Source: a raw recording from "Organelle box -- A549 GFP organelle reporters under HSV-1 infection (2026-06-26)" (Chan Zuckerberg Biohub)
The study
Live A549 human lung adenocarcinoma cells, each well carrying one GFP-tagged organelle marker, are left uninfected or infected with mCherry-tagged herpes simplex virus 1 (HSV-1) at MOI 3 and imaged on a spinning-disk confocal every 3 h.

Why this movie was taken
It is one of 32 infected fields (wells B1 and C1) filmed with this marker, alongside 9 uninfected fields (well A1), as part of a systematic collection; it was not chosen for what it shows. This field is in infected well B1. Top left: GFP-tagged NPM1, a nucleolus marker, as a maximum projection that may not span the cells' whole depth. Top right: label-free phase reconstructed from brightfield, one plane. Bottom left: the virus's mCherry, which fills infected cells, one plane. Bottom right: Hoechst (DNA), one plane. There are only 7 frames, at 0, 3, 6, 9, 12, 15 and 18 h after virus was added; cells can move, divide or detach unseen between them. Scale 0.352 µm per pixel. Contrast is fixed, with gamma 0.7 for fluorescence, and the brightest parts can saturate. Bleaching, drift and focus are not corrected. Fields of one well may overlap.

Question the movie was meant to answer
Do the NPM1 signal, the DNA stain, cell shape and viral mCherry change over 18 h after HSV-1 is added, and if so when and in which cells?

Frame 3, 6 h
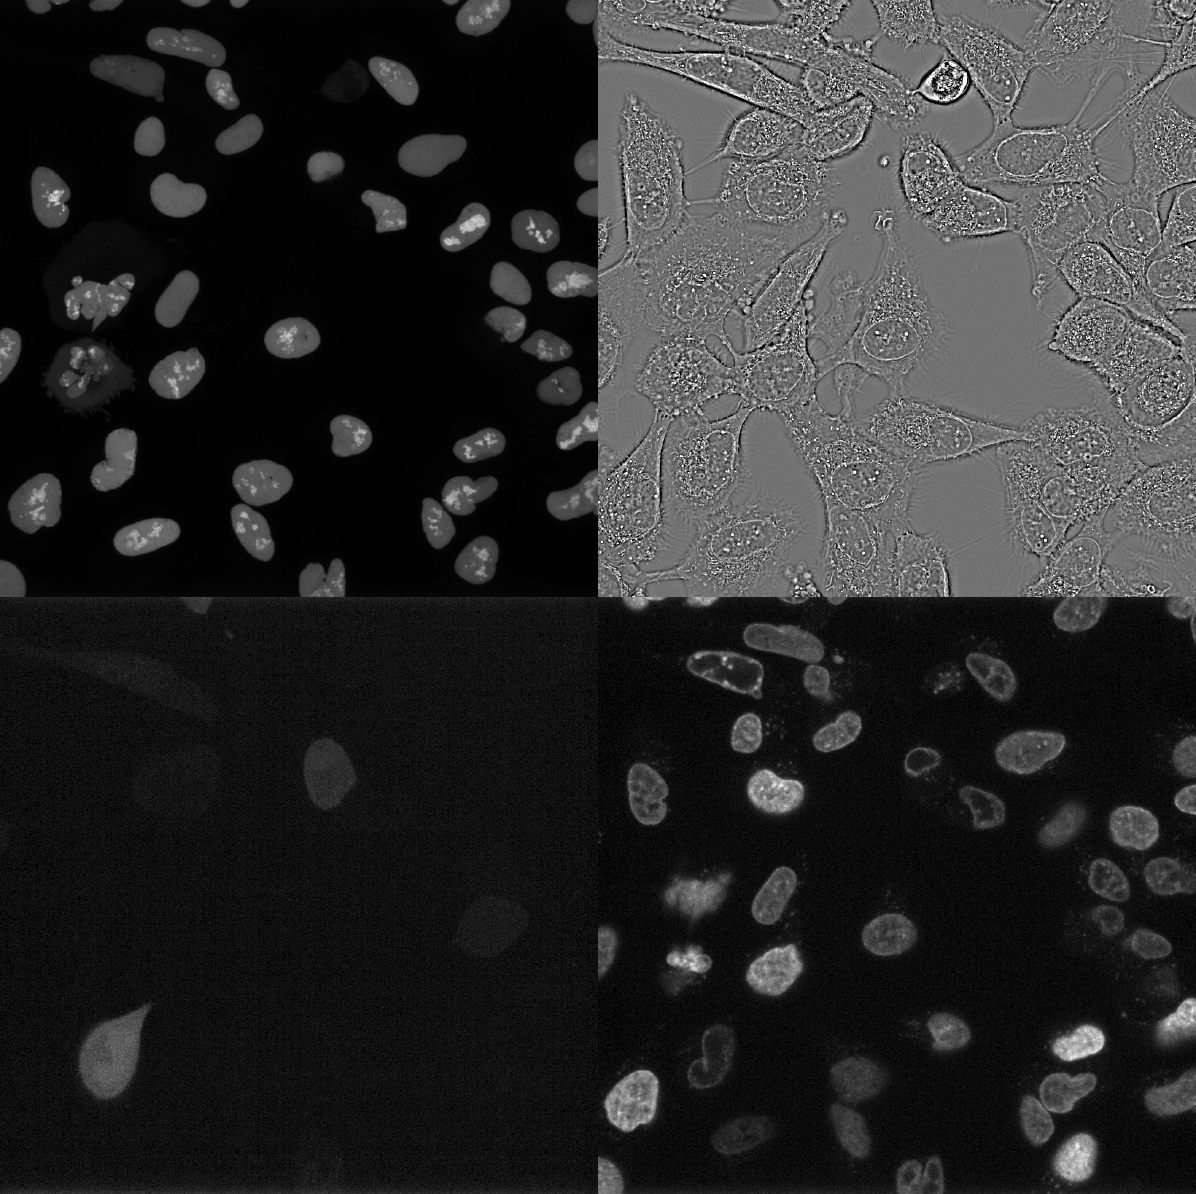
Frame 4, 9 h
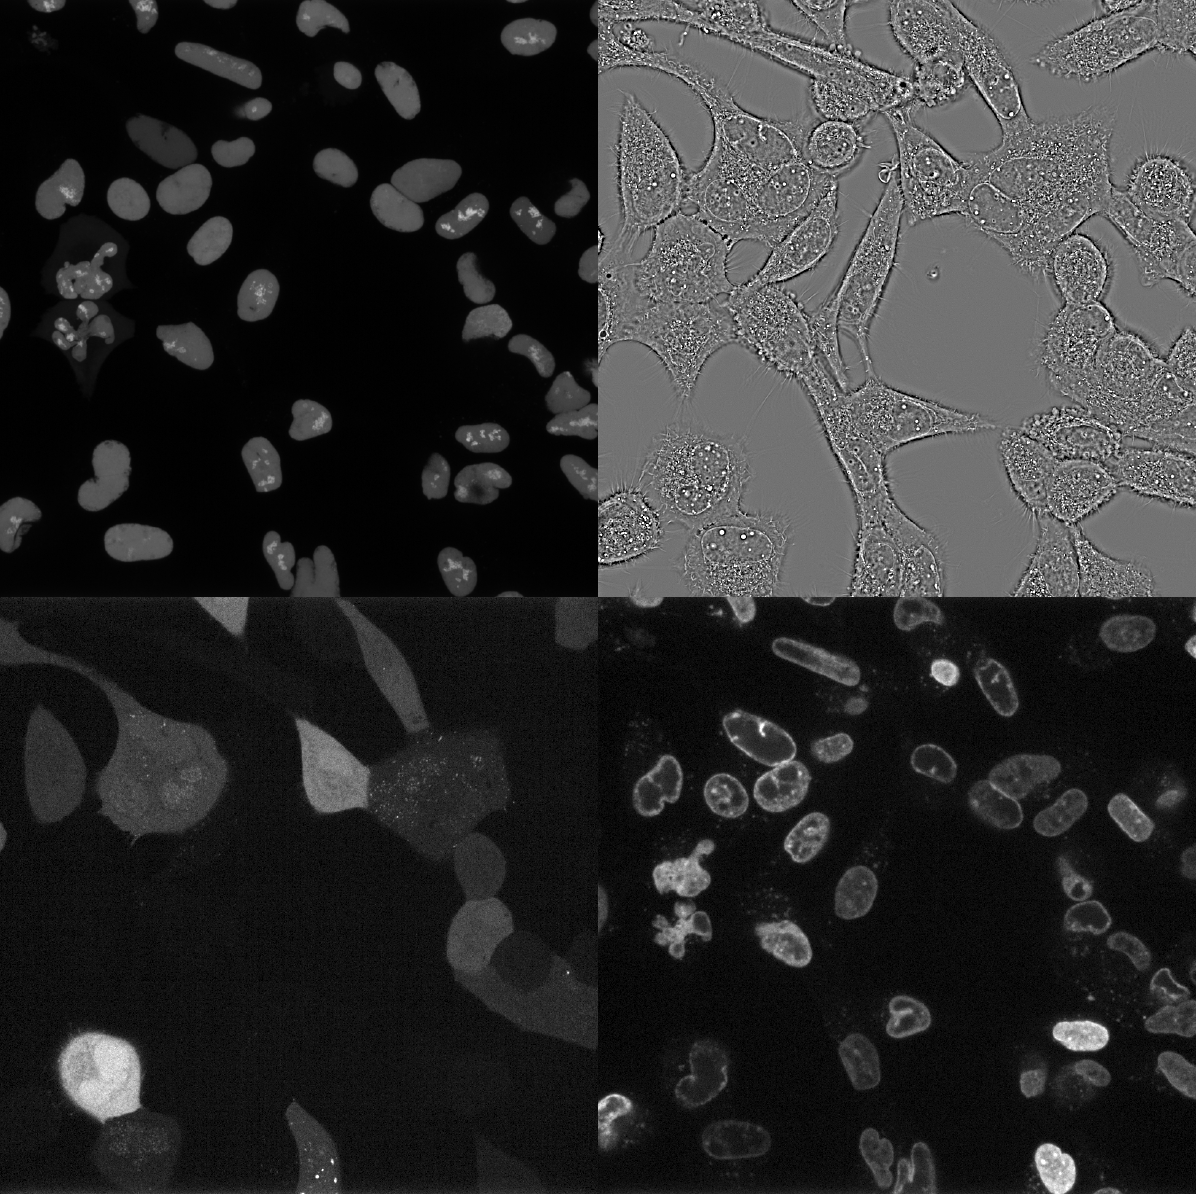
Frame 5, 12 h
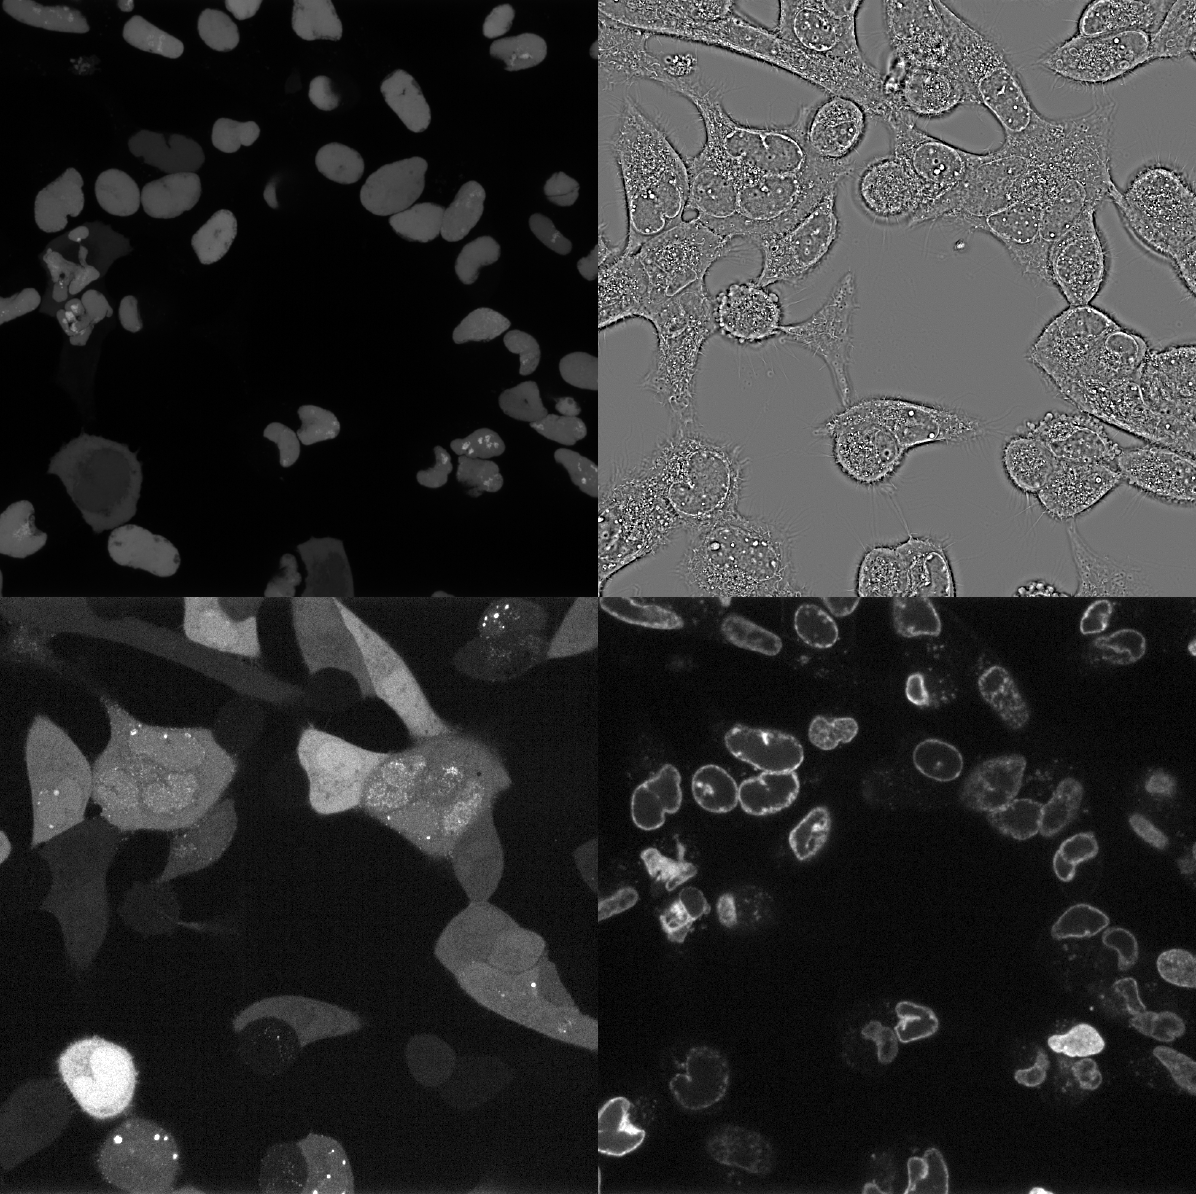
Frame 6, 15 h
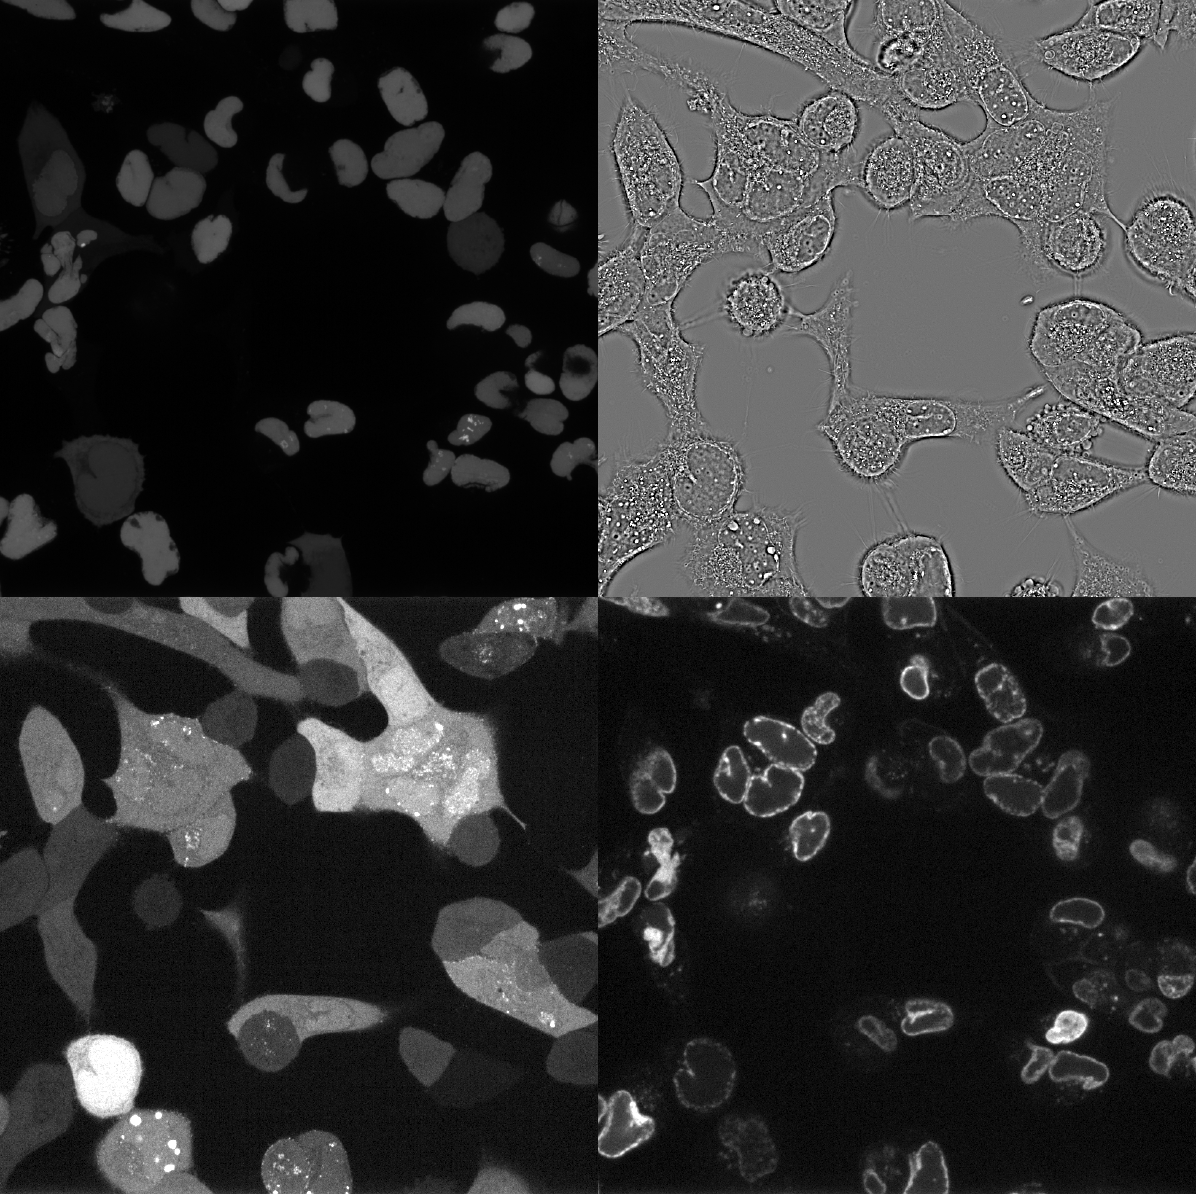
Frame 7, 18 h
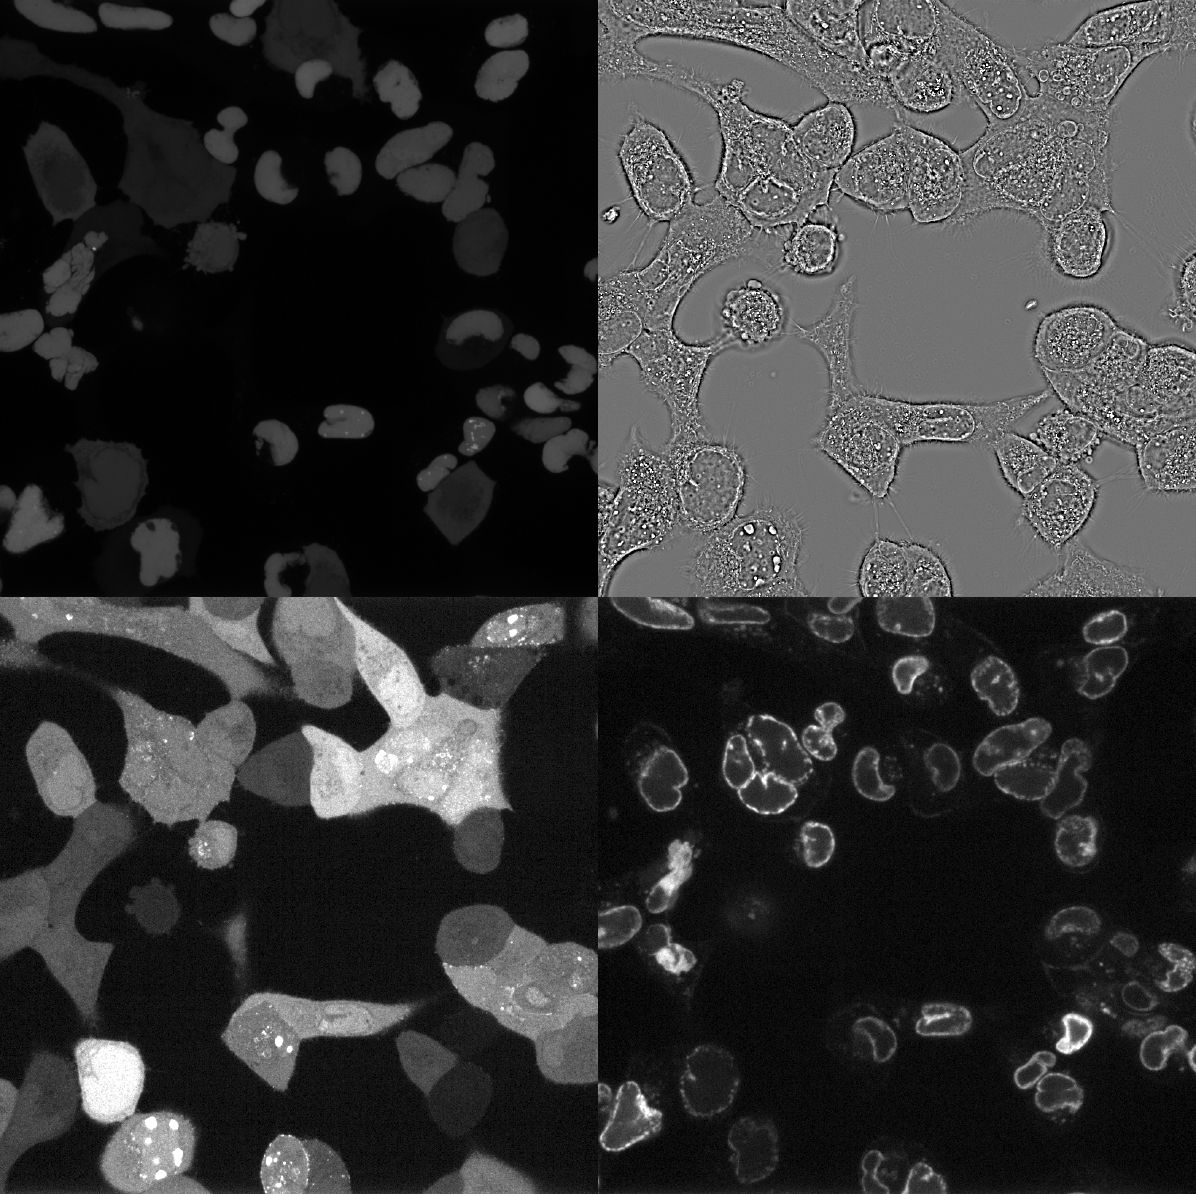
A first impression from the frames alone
NPM1 stays lower in the nucleus than in the cytoplasm for at least 6 h. Seen: from 12 to 18 h this cell's nucleus is a darker oval inside brighter NPM1 cytoplasm, and the inversion does not even out. Inference: passive leakage through a broken envelope should tend toward equality, so a sustained inversion suggests net export, cytoplasmic retention, or a nuclear interior (perhaps filled by replication compartments) that excludes NPM1. The persistent DNA rim fits an envelope that is still organised. Projection thickness in a rounded cell could contribute.

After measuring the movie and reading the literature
Nucleolar protein dips in nucleus, then evens out
In the brightest herpes-infected cell the nucleus holds less of the nucleolar protein NPM1 than the cytoplasm at 12 h, but the difference is gone by 15 h, so the claimed six-hour persistence is wrong for that cell; about half of the measurable infected cells that had spilled NPM1 show such a dip, and why is untested.

What could not be tested comes first: only a projected GFP image is available, with mCherry in one plane, no single GFP sections, no inert GFP and no transport block. The cause of any nuclear deficit is therefore untested.

The reader said the brightest mCherry cell keeps less NPM1 in its nucleus than in its cytoplasm from 12 to 18 h, without evening out. That is true in one of the three frames. At 9 h NPM1 is all nuclear; at 12 h the nucleus (59) is dimmer than every cytoplasm region (79-88), about 0.7; at 15 h it is about equal and at 18 h equal or slightly higher. The DNA rim lasts throughout. So the sustained inversion on which the argument rests is absent from the cell it was drawn from. A second cell, at the bottom edge, does stay inverted for 6 h (0.60, 0.67, 0.68).

A nuclear deficit is nonetheless repeatable. Among 19 measurable infected cells that had spilled NPM1, 10 show it in some frame and 9 do not. All three further infected movies contain it, in both wells. None was found in interphase cells of two uninfected fields, though one of these was checked only by a test that misses cases. Of five inverted cells followed further, all five rose toward equality, but they were chosen for starting low and only one got there. One other cell went from clear nuclear excess to deficit in 3 h.

Simple outward leak should stop at equality if NPM1 had equal affinity for both sides. Directional export or cytoplasmic retention would explain a deficit. So would partial exclusion of a large protein from the altered nuclear interior. NPM1 is lower than mCherry in 10 of 10 inverted nuclei, which favours something specific to NPM1 or to its size; but mCherry is itself below the cytoplasm in 5 of those 10, which favours a general component. I cannot separate these. A maximum projection does not add depth and so is an unlikely source of a dark nucleus, but it could produce part of the later evening out, and much of the 18 h change in the named cell is a fall in cytoplasmic signal.

HSV-1 redistribution of NPM1/B23, with UL24 involved, is known (nearest opened: PMC3019417; also), as is late impairment of the nuclear envelope. What is left is a single-cell time course of a deficit that often fades. The primary B23 paper could not be opened, so even that may be in print. The archive's 3D stacks would settle the geometry.

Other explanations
1. Passive spill plus partition bias: NPM1, an oligomer, is partly kept out of the altered nuclear interior or binds cytoplasmic RNA. For: 5 of 10 inverted nuclei are also mildly low in mCherry, and a larger protein would be excluded more; the interior is uniformly dim with DNA pushed to a rim. Against: the named nucleus equalises with its rim unchanged; published work finds the enlarged replication compartment of low biomolecular density. About 35%.
2. Geometry and projection: a maximum projection does not add depth, so it cannot easily make a dark nucleus, but thin or vacuolated periphery lowers cytoplasm and cytoplasm over the nucleus can hide a deficit, so it could produce part of the later evening out and the values above 1. Named cell: nucleus rose only 59 to 71 while cytoplasm fell 83 to about 60 then 47, so much of the 18 h change is loss of cytoplasmic signal. About 20%.
3. Tag cleavage to free GFP: fits evening out, not inversion. About 5%.
4. Other, about 5%. Mitosis is excluded for the named cell by the continuous rim; bleaching or drift cannot invert a ratio within one frame.

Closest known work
Nearest opened: PMC3019417, meeting abstract: HSV-1 redistributes B23/NPM1, UL24 is involved and sufficient. Same protein and virus. Left as new: a single-cell time course of the nucleus/cytoplasm ratio, including a nuclear deficit that fades.
PMC10535440 (opened, passages): cites UL24-driven B23 redistribution; the primary paper (Lymberopoulos 2011, Virology) was not available here and may show cytoplasmic B23.
PMC13757682 (opened, passages): review; nucleolin, B23 and fibrillarin leave nucleoli; no inversion in passages read.
PMC6584977 (opened, passages): pore dilation and envelope impairment by electron microscopy, Vero cells; no NPM1 in passages read.
PMC12818678 (opened, passages): replication compartment has low biomolecular density.
PMC7948757 (opened, passages): staged HSV-1 reporter imaging; no NPM1 in passages read.
PMC7402337 (not opened, abstract): NPM1 shuttles between nucleus and cytoplasm.

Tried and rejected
Automatic Hoechst mask/ring test on all movies: finds the named cell at 12 h and one B_1_6 cell but misses visible inverted cells, so its zeros are weak evidence. It also ran on a folder 'other5' I did not open by name; its hit is metaphase and is not counted. Integrated GFP dropped: masks merge a neighbour and a maximum projection does not conserve signal. Some hand regions lay outside cells. In a check masks that took in a neighbour were not used: main 57,190 and 475,245 at 18 h, B_1_6 60,465 at 15 h (1.04; hand regions give 0.61 against the brightest cytoplasm and 0.90 against the dimmest), B_1_6 365,35 at 18 h. The named cell's mCherry ratio of 4.24 at 12 h is rejected because the cell is narrower in the mCherry plane. An earlier statement that mCherry is not depleted from most inverted nuclei is withdrawn.

